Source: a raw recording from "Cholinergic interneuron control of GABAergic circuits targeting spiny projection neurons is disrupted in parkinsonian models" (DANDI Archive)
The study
The authors ask how striatal cholinergic interneurons, which release acetylcholine, act on GABAergic circuits targeting spiny projection neurons, in healthy mice and mouse models of Parkinson's disease.

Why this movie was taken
It is one of many repeated trials imaging electrically evoked acetylcholine release in control and Parkinson's-model mice. This is a control male C57BL/6 mouse (mouse 2, slice 3, field 1, trial 3): a live 280 µm sagittal slice, two-photon imaging of striatum at 920 nm. GRAB-ACh3.0 is a membrane sensor that brightens when it binds extracellular acetylcholine. Left: fluorescence, fixed contrast. Right: dF/F against the 3 s before the pulse, black -20%, white +150%. The field is a disc 50 µm across; black corners and central dot are unscanned. 164 frames, about 0.051 s apart, 0 to 8.374 s. A single electrical pulse is logged at 4.95 s (about frame 97), from a bipolar electrode outside the field. Three-frame temporal smoothing blurs timing by about a frame; spatial smoothing, heavier on the right, hides fine detail. Fine flicker is photon noise. Motion and bleaching are uncorrected. Any drug in this trial is not stated. The recording was not chosen for its content.

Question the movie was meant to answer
Does sensor fluorescence change around a single electrical pulse and, if so, when, where, how much and for how long?

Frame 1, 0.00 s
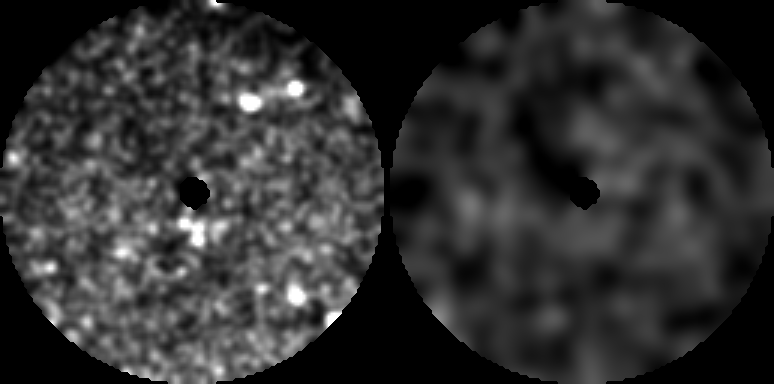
Striatal cholinergic interneurons are only a percent or two of the neurons here, but other work shows that each fills the neuropil with a dense, varicose axon and that many fire spontaneously even in slices. Acetylcholine from those varicosities acts on nicotinic receptors, including those on GABAergic interneurons and dopamine axons, and on muscarinic receptors on spiny projection neurons and the cholinergic terminals themselves, until acetylcholinesterase breaks it down. GRAB-ACh3.0, built on a muscarinic receptor, sits in cell membranes and reports the transmitter reaching them. It shows neither the releasing axons directly nor the GABAergic response downstream. The coming pulse should depolarise cholinergic axons and test how much they release together and how quickly the signal clears.

For now the tissue is unstimulated, almost five seconds before the pulse. Sensor-bearing membrane fills the field as fine-grained neuropil, with no single cell clearly outlined. A few compact bright spots are probably sensor accumulations or autofluorescent material such as lipofuscin; brightness alone does not mark them as release sites. Averaged over the field, dF/F already lies about 9% above the reference taken just before the pulse, so the signal starts high; still-unbleached sensor and extra tonic acetylcholine would look alike here. The weak patches, including the darker strip beside the unscanned centre, cannot be told from photon noise in one frame.

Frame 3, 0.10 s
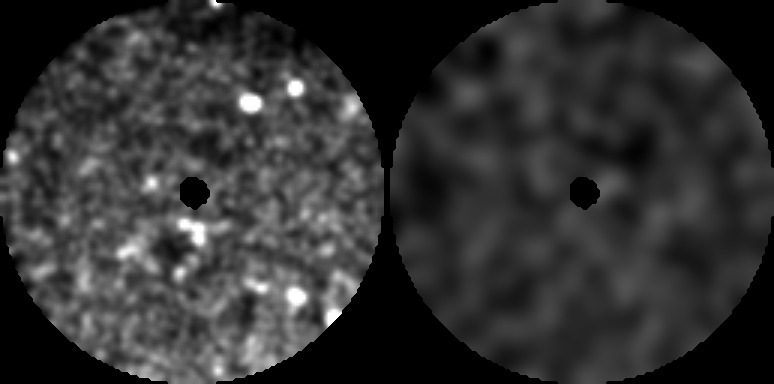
The striatal neuropil is unstimulated and shows no local acetylcholine release above the noise. GRAB-ACh3.0 signal as a whole remains about 10% above its later pre-pulse level, so tonic acetylcholine, unbleached sensor or both are raising the starting point. The darker dF/F strip beside the unscanned centre is largely gone one frame later and a different dark patch appears elsewhere, so the strip was most likely photon noise rather than a local dip in transmitter. A faint lighter patch next to the centre lasts through these frames, but it is weak, and temporal smoothing makes neighbouring frames share photons, so it is not evidence of spontaneous release.

The compact bright spots hold their place, as deposits or sensor clusters would; the brightest are clipped by the display, so their steady look says little about their signal. The gap a few micrometres wide beside the bright cluster below the centre, and the dim zone at the upper edge, also persist. These are probably places with little sensor membrane, such as the inside of a cell or thick process, a vessel or a myelinated bundle.

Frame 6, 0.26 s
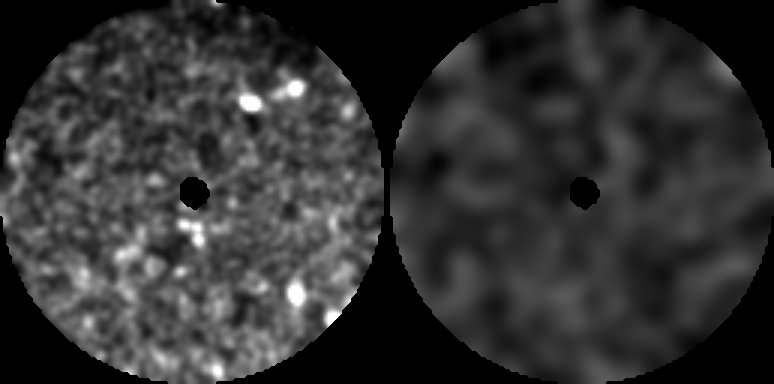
The striatal neuropil is still unstimulated, and no local release event stands out. GRAB-ACh3.0 itself helps here: it keeps fluorescing until acetylcholine unbinds, so a real local release should rise fast and fade more slowly in one place. Instead, the weak dF/F patches rearrange within 0.05 to 0.15 s, and the lighter one beside the unscanned centre has gone, as photon noise would. A newer patch at the field's upper edge spans only the last two frames, which share photons through smoothing, so it is not convincing either. The whole field holds at about 11% above its pre-pulse reference, so no early decline has begun yet.

The brightest compact spots stay put, so the tissue has not visibly drifted. The small spot beside the centre and the gap below it look fainter for a moment; with so few photons per frame that is expected of real but dim structures. Sparse, unsynchronised cholinergic firing could still go undetected.

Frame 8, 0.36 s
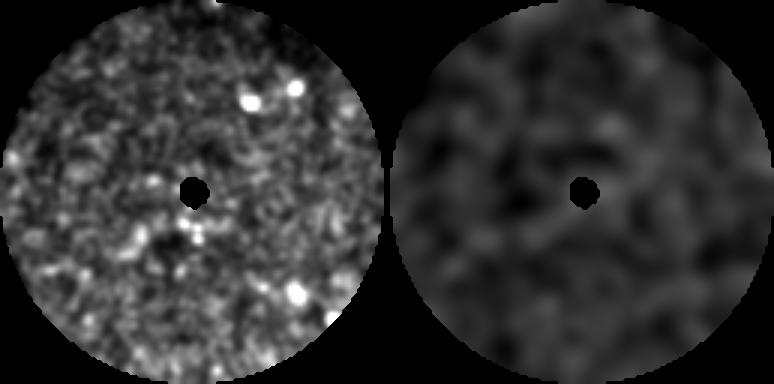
The striatal neuropil remains unstimulated, with no local acetylcholine release or pause standing out from the noise. Averaged over the field, GRAB-ACh3.0 dF/F slips from about 11% to 9% above the pre-pulse reference, a first hint that the high starting level is coming down. Bleaching of the sensor or settling of tonic acetylcholine could do this. Dark dF/F patches form above and beside the unscanned centre within about 0.1 s. A real local fall would probably appear more slowly, because transmitter must clear and unbind from the sensor, and would be less sharply patchy, so photon noise explains them better. The weak lighter patch above the centre changes shape from frame to frame, and these frames partly share photons, so it is not a convincing release site.

The small spot beside the centre and the gap below it are distinct again in the same places, as real structures seen with few photons would be. The gap, roughly 4 µm across and edged by brighter neuropil, is small for a spiny projection neuron soma cut through its middle; a capillary, a thick dendrite or the edge of a soma are possible.

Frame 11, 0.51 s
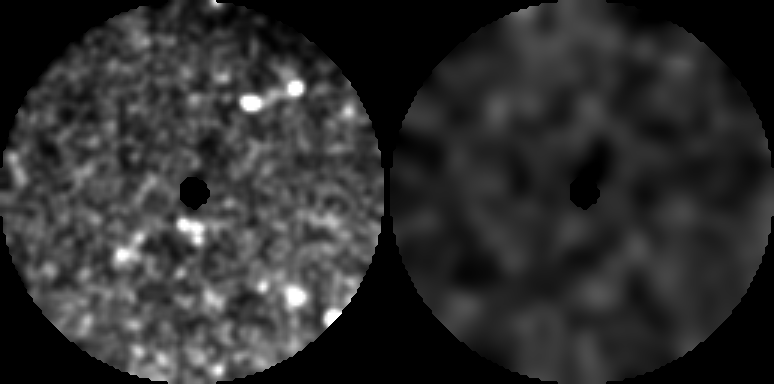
The striatal neuropil stays unstimulated, and no local acetylcholine release or pause stands out. The sensor signal across the whole field continues to sink, from about 9% to 7% above the pre-pulse reference. A uniform slide of this kind fits bleaching or a slow fall in tonic acetylcholine better than release stopping at one site. A dark dF/F patch lies just above the unscanned centre throughout, but it shrinks from a broad arc to a narrow streak within 0.15 s. It overlaps a dim part of the neuropil, where few sensor photons make the ratio especially noisy, so it is weak evidence for a local fall in acetylcholine. The lighter patches also shift, without the fixed site and slow decay expected of release.

The first and last frames share no photons through smoothing, so the gap below the centre and its bright border, present in both, are probably real anatomy. The small spot beside the centre is fainter but still brighter than its surroundings. A faint bridge now joins the two bright spots near the upper edge; it could be a thin process between them, but it is clear only in the last two frames, which share photons.

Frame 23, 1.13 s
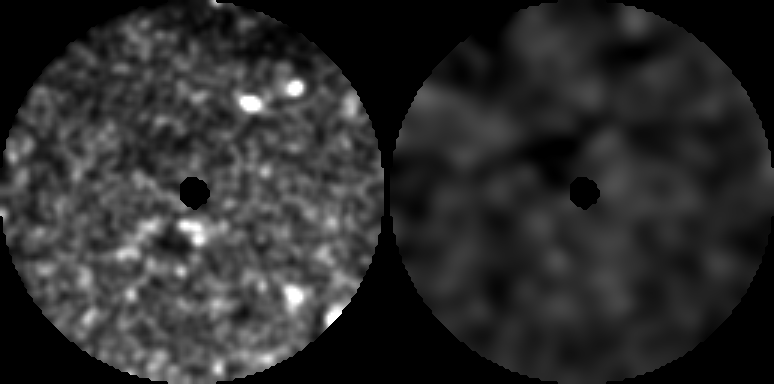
The striatal neuropil stays unstimulated, with no synchronous acetylcholine release or pause above the noise, but its overall signal is drifting down. Field-averaged dF/F falls from about 7% to 5% above the reference of 1.95 to 4.95 s; a bump to 8% at 1.03 s is too small and brief to call release. Bleaching under the scanning laser is the simplest cause, since unstimulated stretches of other control recordings also begin high and fall, though declining tonic acetylcholine could add to it. In other slice work, cholinergic interneurons fire at roughly one to several spikes per second, so axons crossing this field may well have fired during these 0.6 s. Unsynchronised release, held down by muscarinic autoreceptors and hydrolysed by acetylcholinesterase, is probably too small to see here. The dark dF/F patch above the unscanned centre largely vanishes by 0.62 s, and dark patches come and go nearby before a broad one forms at 1.13 s, as noise in dim neuropil would.

The gap below the centre is now clear in frame after frame, with a partial rim of bright neuropil, strengthening the case for a real cell part or vessel. The bridge between the two upper bright spots recurs in frames sharing no photons, so it is more credible, though faint by 1.13 s.

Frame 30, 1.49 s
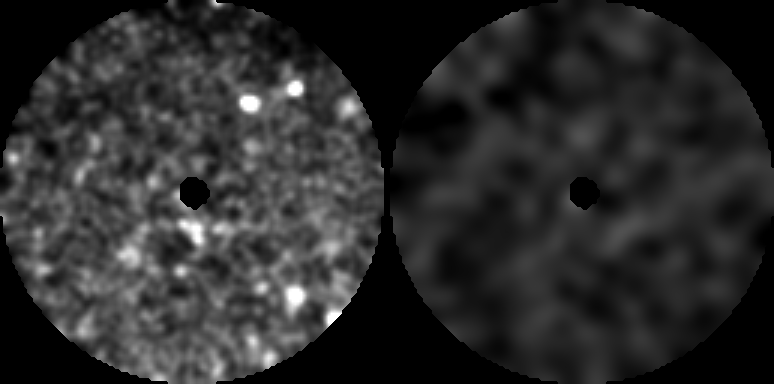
The striatal neuropil remains unstimulated, with no acetylcholine release or pause standing out from the noise. The field-wide decline is slowing, from about 5% to 3.5% above the pre-pulse reference, as bleaching levelling off would, or tonic acetylcholine settling. Two lighter dF/F patches, one above and one beside the unscanned centre, are clearest at 1.18 and 1.23 s but have gone by 1.34 s. GRAB-ACh3.0 would probably hold a local release signal longer than that, and the two frames share photons. The dark patch above the centre also breaks up, and others form nearer the field's edge, so it shows no sustained local fall in acetylcholine. Any spontaneous release is therefore steady, or too sparse and brief to resolve here.

The gap below the centre persists with its bright cluster, although the far side of its rim brightens and then weakens, so only part of that border is secure. The bridge between the two upper bright spots is too dim to follow in these frames, which leaves a thin joining process possible. The spots have not moved, so the tissue remains steady.

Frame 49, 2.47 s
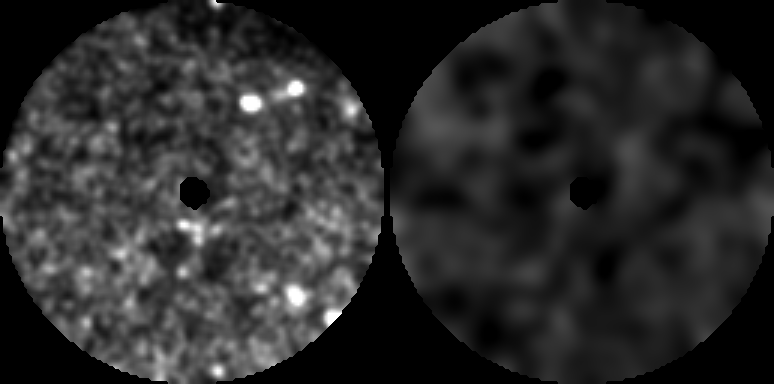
The striatal neuropil stays at rest through this second, with no acetylcholine release or pause standing out. The dF/F patches rearrange every 0.15 s, between frames that share no photons. A lighter area near the upper-left edge appears only at 2.47 s, so it cannot yet be called release. In other work, synchronous cholinergic firing drives dopamine axons through nicotinic receptors. No such field-wide acetylcholine surge is visible here, which fits axons that are silent or firing out of step. From 1.95 s the frames belong to the baseline itself, so a mean near zero says little about tonic acetylcholine.

The gap below the centre persists and is sharpest at 2.16 s, with a nearly complete rim, as expected for a sensor-free interior bounded by labelled membrane. The bridge between the two upper bright spots is visible in several independent frames; a thin process is possible, though overlapping blur from the spots could contribute.

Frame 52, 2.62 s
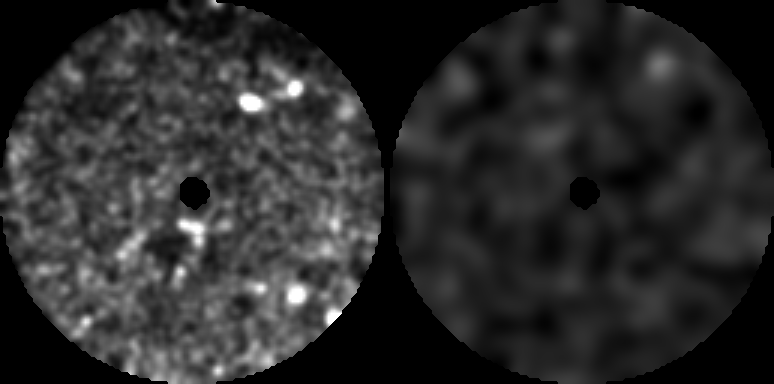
The striatal neuropil stays at rest, and no acetylcholine release stands out. The lighter dF/F area near the upper-left edge, left open in the last note, breaks up at 2.52 s and is gone by 2.57 s. That is probably too quick for GRAB-ACh3.0 to unbind after real local release, so photon noise is the better reading. A smaller patch appears at 2.57 s beside the outer of the two upper bright spots, where the membrane signal also shows a short spur. Both panels come from the same photons and these two frames partly share them, so the match is not independent evidence; release from a nearby varicosity would have to persist there and then decay.

The gap below the centre persists, now with bright neuropil along its far side as well, again fitting a sensor-poor interior bordered by labelled membrane. A second dark area beside it at 2.47 s soon fills in, so it was probably noise.

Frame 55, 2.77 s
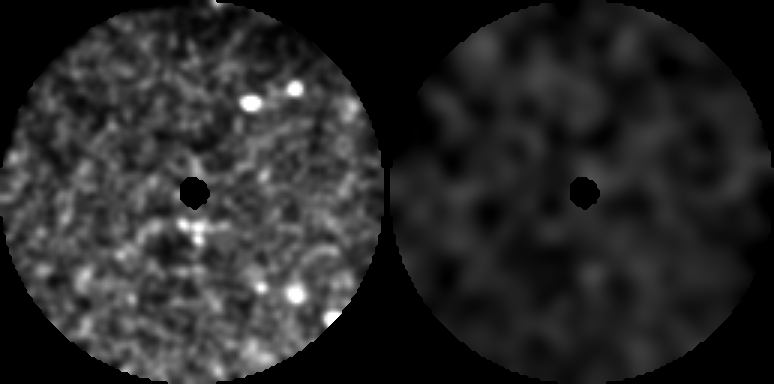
The striatal neuropil is still at rest, with no acetylcholine release standing out. The patch beside the outer upper bright spot, left open in the last note, weakens by 2.67 s and is gone at 2.72 s, along with the short membrane spur. It fell at least as fast as it rose, whereas release should rise fast and fade slowly as GRAB-ACh3.0 unbinds, so photon noise is the better reading, though a very small, brief event cannot be excluded. A lighter patch beside the unscanned centre at 2.67 s is equally short-lived. The lighter areas near the upper-left edge shift position rather than fading at one site, so they do not mark a releasing varicosity.

The two upper bright spots stay in place, and the faint bridge between them drops into the noise of these few frames without being ruled out. The gap below the centre persists with its bright cluster. Its far rim looks weak, apart from a small bright dot that keeps recurring there.

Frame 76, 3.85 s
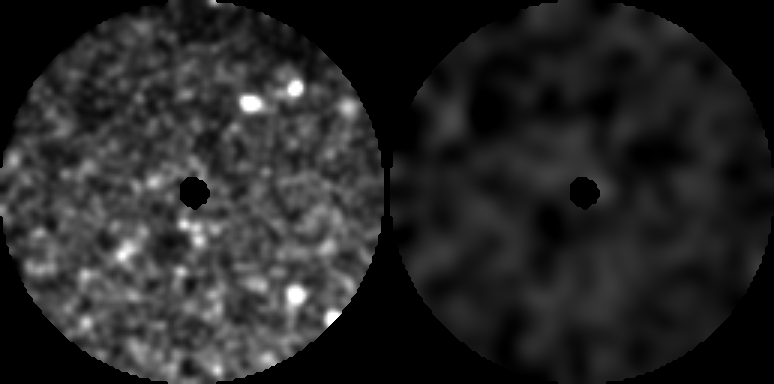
The striatal neuropil stays at rest for another second, with no acetylcholine release or pause above the noise. Dark dF/F patches on one side of the field look deep, but they are a streak near the unscanned centre at 3.29 s, a cluster toward the edge at 3.49 s and a different strip by 3.70 s. A true fall in tonic acetylcholine should hold its place while the sensor unbinds and then recover as release resumes, so photon noise in dim neuropil is more likely. The field as a whole sinks by only about two percentage points, continuing the slow drift seen since the start. No field-wide rise appears either, so any ongoing cholinergic firing is probably asynchronous, with acetylcholinesterase limiting its build-up.

The gap below the centre persists, with a nearly complete rim at 2.98 s. Bright neuropil opposite its main cluster recurs in frames sharing no photons, so that part of the border is secure. The gap is still probably a sensor-poor interior, of a cell part or vessel.

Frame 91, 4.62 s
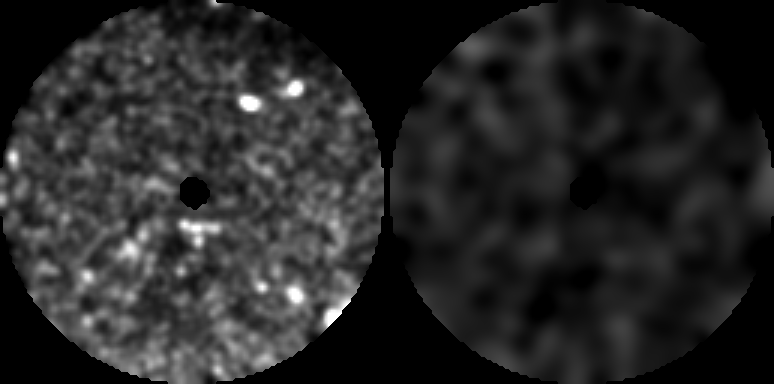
The striatal neuropil stays at rest to about a third of a second before the pulse, with no acetylcholine release or pause above the noise. In other work, muscarinic M2 and M4 autoreceptors restrain acetylcholine release (PMC4204445). With no synchronous release visible in 4.6 s, the terminals probably meet the pulse with only whatever restraint tonic firing imposes. The strongest lighter dF/F patches, toward the upper edge at 4.01 s, have faded by 4.11 s, and those at 4.62 s lie elsewhere. A real response should exceed this shifting patchwork, which averages to within about one percentage point over the whole field, and should decay more slowly.

The gap below the centre persists. Its far rim nearly closes at 4.01 s and opens again by 4.21 s, as noise on a patchy border would. At 4.62 s the bright cluster beside it is drawn into a short bar along the neighbouring neuropil, an arm faintly present in many earlier frames too, so it is probably part of a real process. The brightest spots have not moved, so tissue drift should not mimic a response.

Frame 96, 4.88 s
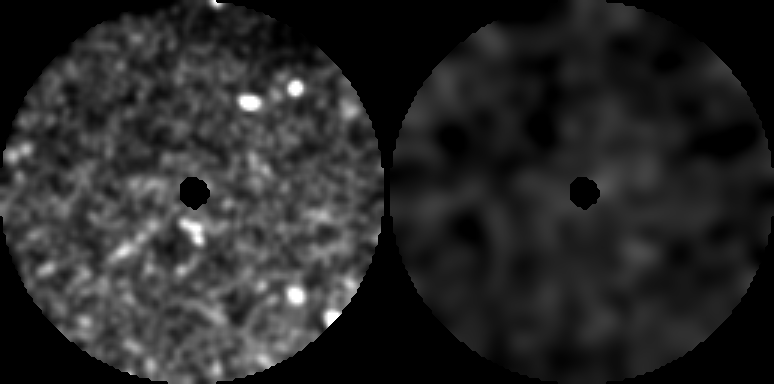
The striatal neuropil is still at rest in this last view before the pulse, with no acetylcholine release or pause above the noise. The lighter dF/F area above the unscanned centre at 4.78 s breaks up by 4.88 s, while another forms beside the centre. Real release would probably stay put and fade more slowly as acetylcholine leaves the sensor. Averaged over the field, the signal stays within two or three percentage points of baseline. The terminals therefore reach the pulse with no visible synchronous release just before it, so a field-wide rise afterwards could reasonably be attributed to the stimulus.

A thin oblique line of sensor-bearing membrane beside the gap below the centre is clear at both 4.73 and 4.88 s, which share no photons. It has lain there through the earlier frames as part of the gap's bright border, so its apparent lengthening is photon noise, not growth. It may be a dendrite, an axon or the membrane of whatever fills the gap. The short bar noted at 4.62 s fades towards a compact cluster by 4.83 s, which the same noise could explain.

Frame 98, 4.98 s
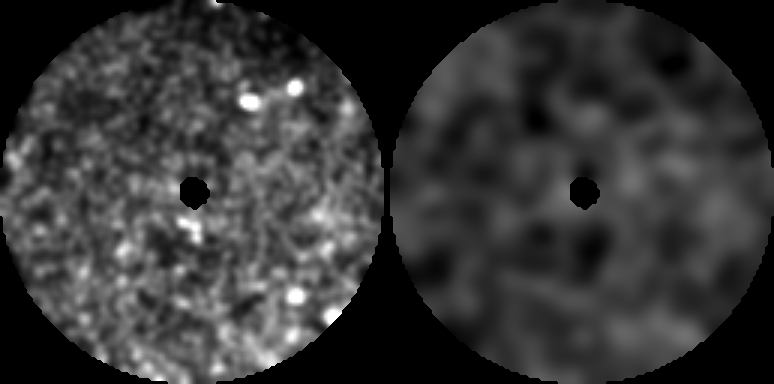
The striatal cholinergic axons have just been driven to release acetylcholine together. GRAB-ACh3.0 brightens across the neuropil: field-averaged dF/F goes from about -1% at 4.88 s to 7% at 4.93 s and 16% at 4.98 s, more than ten times the frame-to-frame noise. Unlike the earlier shifting patches, the rise spans both sides of the unscanned centre and strengthens over consecutive frames. At 4.93 s the inner neuropil leads the rim, but the pulse fell partway through that frame and other recordings of this kind show the same centre-first order, so the order of scanning, rather than a wave of acetylcholine, probably explains it. Such a broad onset fits one shock exciting many overlapping axons. In other work release sites lie only about 2 µm apart (PMC10611775), too close to separate with this smoothing, so transmitter from many varicosities blends. Persistence in later frames is still needed to confirm it.

Dark dF/F patches remain, including one beside the bright cluster below the centre. A bright deposit that does not respond to acetylcholine, or sensor-poor structure, could explain that one, but so could noise. The oblique line beside the gap is less distinct in this frame, as photon noise would make it.

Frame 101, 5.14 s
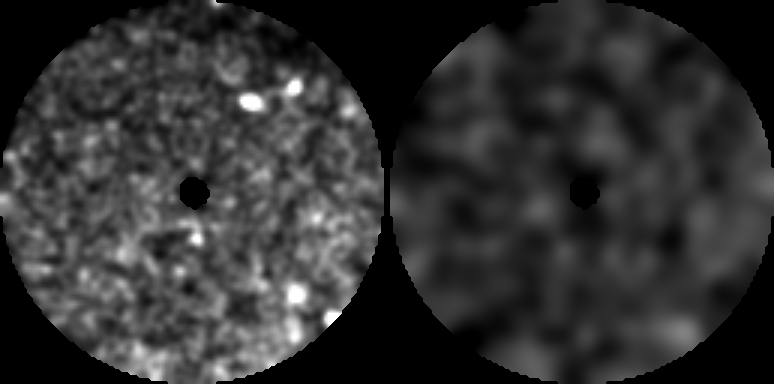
The released acetylcholine is already being cleared. GRAB-ACh3.0 peaks at 5.03 s, with field-averaged dF/F near 17%, about 19 percentage points above the level just before the pulse, then falls to 14% at 5.09 s and 10% at 5.14 s. A single volley, with acetylcholinesterase hydrolysing transmitter and no further synchronous release, would produce such a brief transient. Because the field average is steady to about one percentage point, the peak and the fast fall are real, so the sensor must be able to lose much of its signal within about 0.1 s here.

The response is uneven. A strip of neuropil roughly 10 by 6 µm near the lower-right edge brightens by about 45%, more than twice the field average, and is still the lightest area at 5.14 s. The light and dark pattern at 4.98 s partly recurs at 5.14 s, in frames that share no photons, so some of it reflects tissue rather than noise: denser varicosities, more responsive sensor membrane or less non-responding background. The bright cluster below the centre hardly responds, as expected if much of its light is autofluorescence or sensor that acetylcholine cannot reach. The gap remains sharp, and the dark dF/F over it at 5.03 s weakens by 5.14 s.

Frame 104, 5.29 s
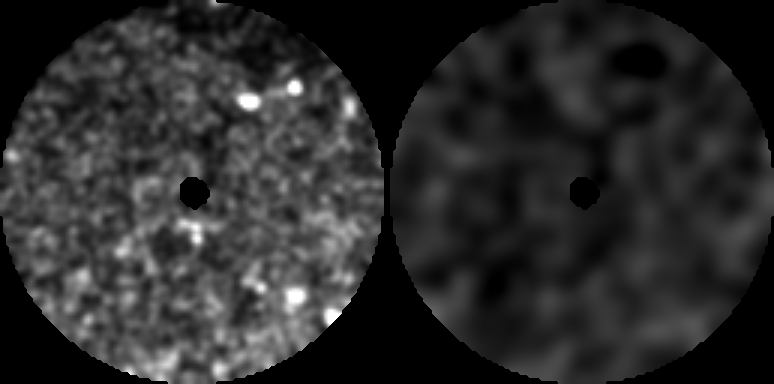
The acetylcholine signal continues to subside, about a third of a second after the pulse. GRAB-ACh3.0 dF/F falls steadily from about 10% at 5.14 s to 3% at 5.29 s, so roughly a quarter of the peak rise is left. The likely cause is a single volley cleared by acetylcholinesterase and diffusion, with the visible decline also limited by transmitter leaving the sensor. No second rise appears, so the terminals show no sign of further synchronous release.

The lower-right neuropil near the edge stays clearly brighter while weakening, still about 23% above its pre-pulse level at 5.29 s, several times its own noise. It began about twice as high as the rest, so lingering longest follows largely from that larger response, perhaps with somewhat slower local clearance.

A very dark dF/F patch forms by 5.29 s in the sensor-poor zone above the two upper bright spots. Cholinergic interneurons can pause after stimulation, but a pause should lower acetylcholine more broadly, so photon noise is likelier. The gap below the centre persists, with the short oblique bright line beside it.

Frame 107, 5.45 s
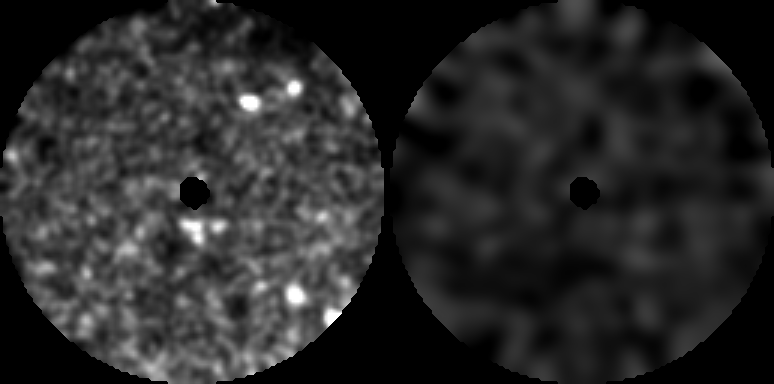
The evoked acetylcholine signal has largely gone by half a second after the pulse. Field-averaged GRAB-ACh3.0 dF/F drops to about zero by 5.45 s, leaving roughly a tenth of the peak above the pre-pulse level. The decline since the peak follows a time constant near 0.2 s. The strongest responder, in the lower-right neuropil, is still visible at 5.34 s, at half its peak, and merges into the surroundings by 5.45 s. Most free transmitter was probably hydrolysed by acetylcholinesterase before this, so the tail would mostly reflect unbinding from the sensor. No second rise appears, so the axons show no synchronous rebound firing.

The deep dF/F patch above the two upper bright spots fills in from 5.34 s and is gone by 5.45 s, while another forms near the opposite edge. Such shifting favours photon noise over a cholinergic pause, although a shallow field-wide dip could be missed.

The bright cluster below the centre shows a side spot from 5.39 s, where its faint arm lies. The oblique line is hard to make out here, as noise in single frames has made it before.

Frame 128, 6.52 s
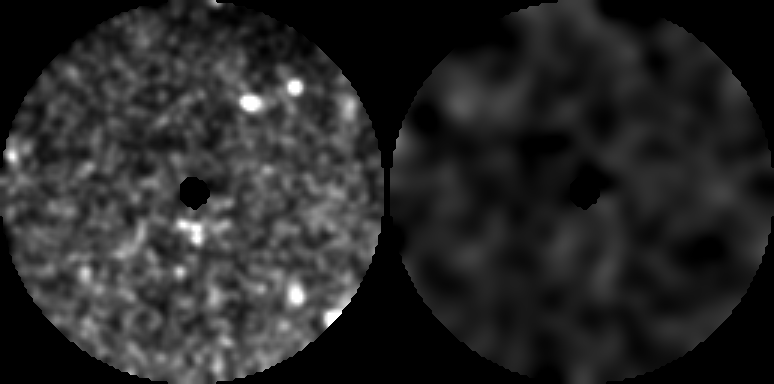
The striatal cholinergic axons show no second synchronous release in the 0.5 to 1.6 s after the pulse, and GRAB-ACh3.0 dF/F stays near baseline across the neuropil, varying by only about one percentage point after a faint tail to 5.6 s. The response therefore looks like one brief volley that is cleared without a visible rebound or lasting undershoot. Cholinergic interneurons may be firing, pausing or held back by muscarinic autoreceptors, but unsynchronised changes of that kind would probably be hidden in this noise.

A lighter patch appears above the unscanned centre at 5.96 s and is gone by 6.06 s. Another, against the centre, builds over about 0.2 s to a peak at 6.42 s and is gone by 6.52 s. That slow rise and faster fall is the reverse of what release and sensor unbinding should give, and the ratio is noisy beside the unscanned dot, so noise is likelier than a local event. The patch in the upper-left neuropil at 6.52 s is new and cannot yet be judged.

The oblique line of sensor-bearing membrane beside the gap shows in several independent frames, clearest at 5.96 and 6.16 s. It is probably a process or part of the gap's border.

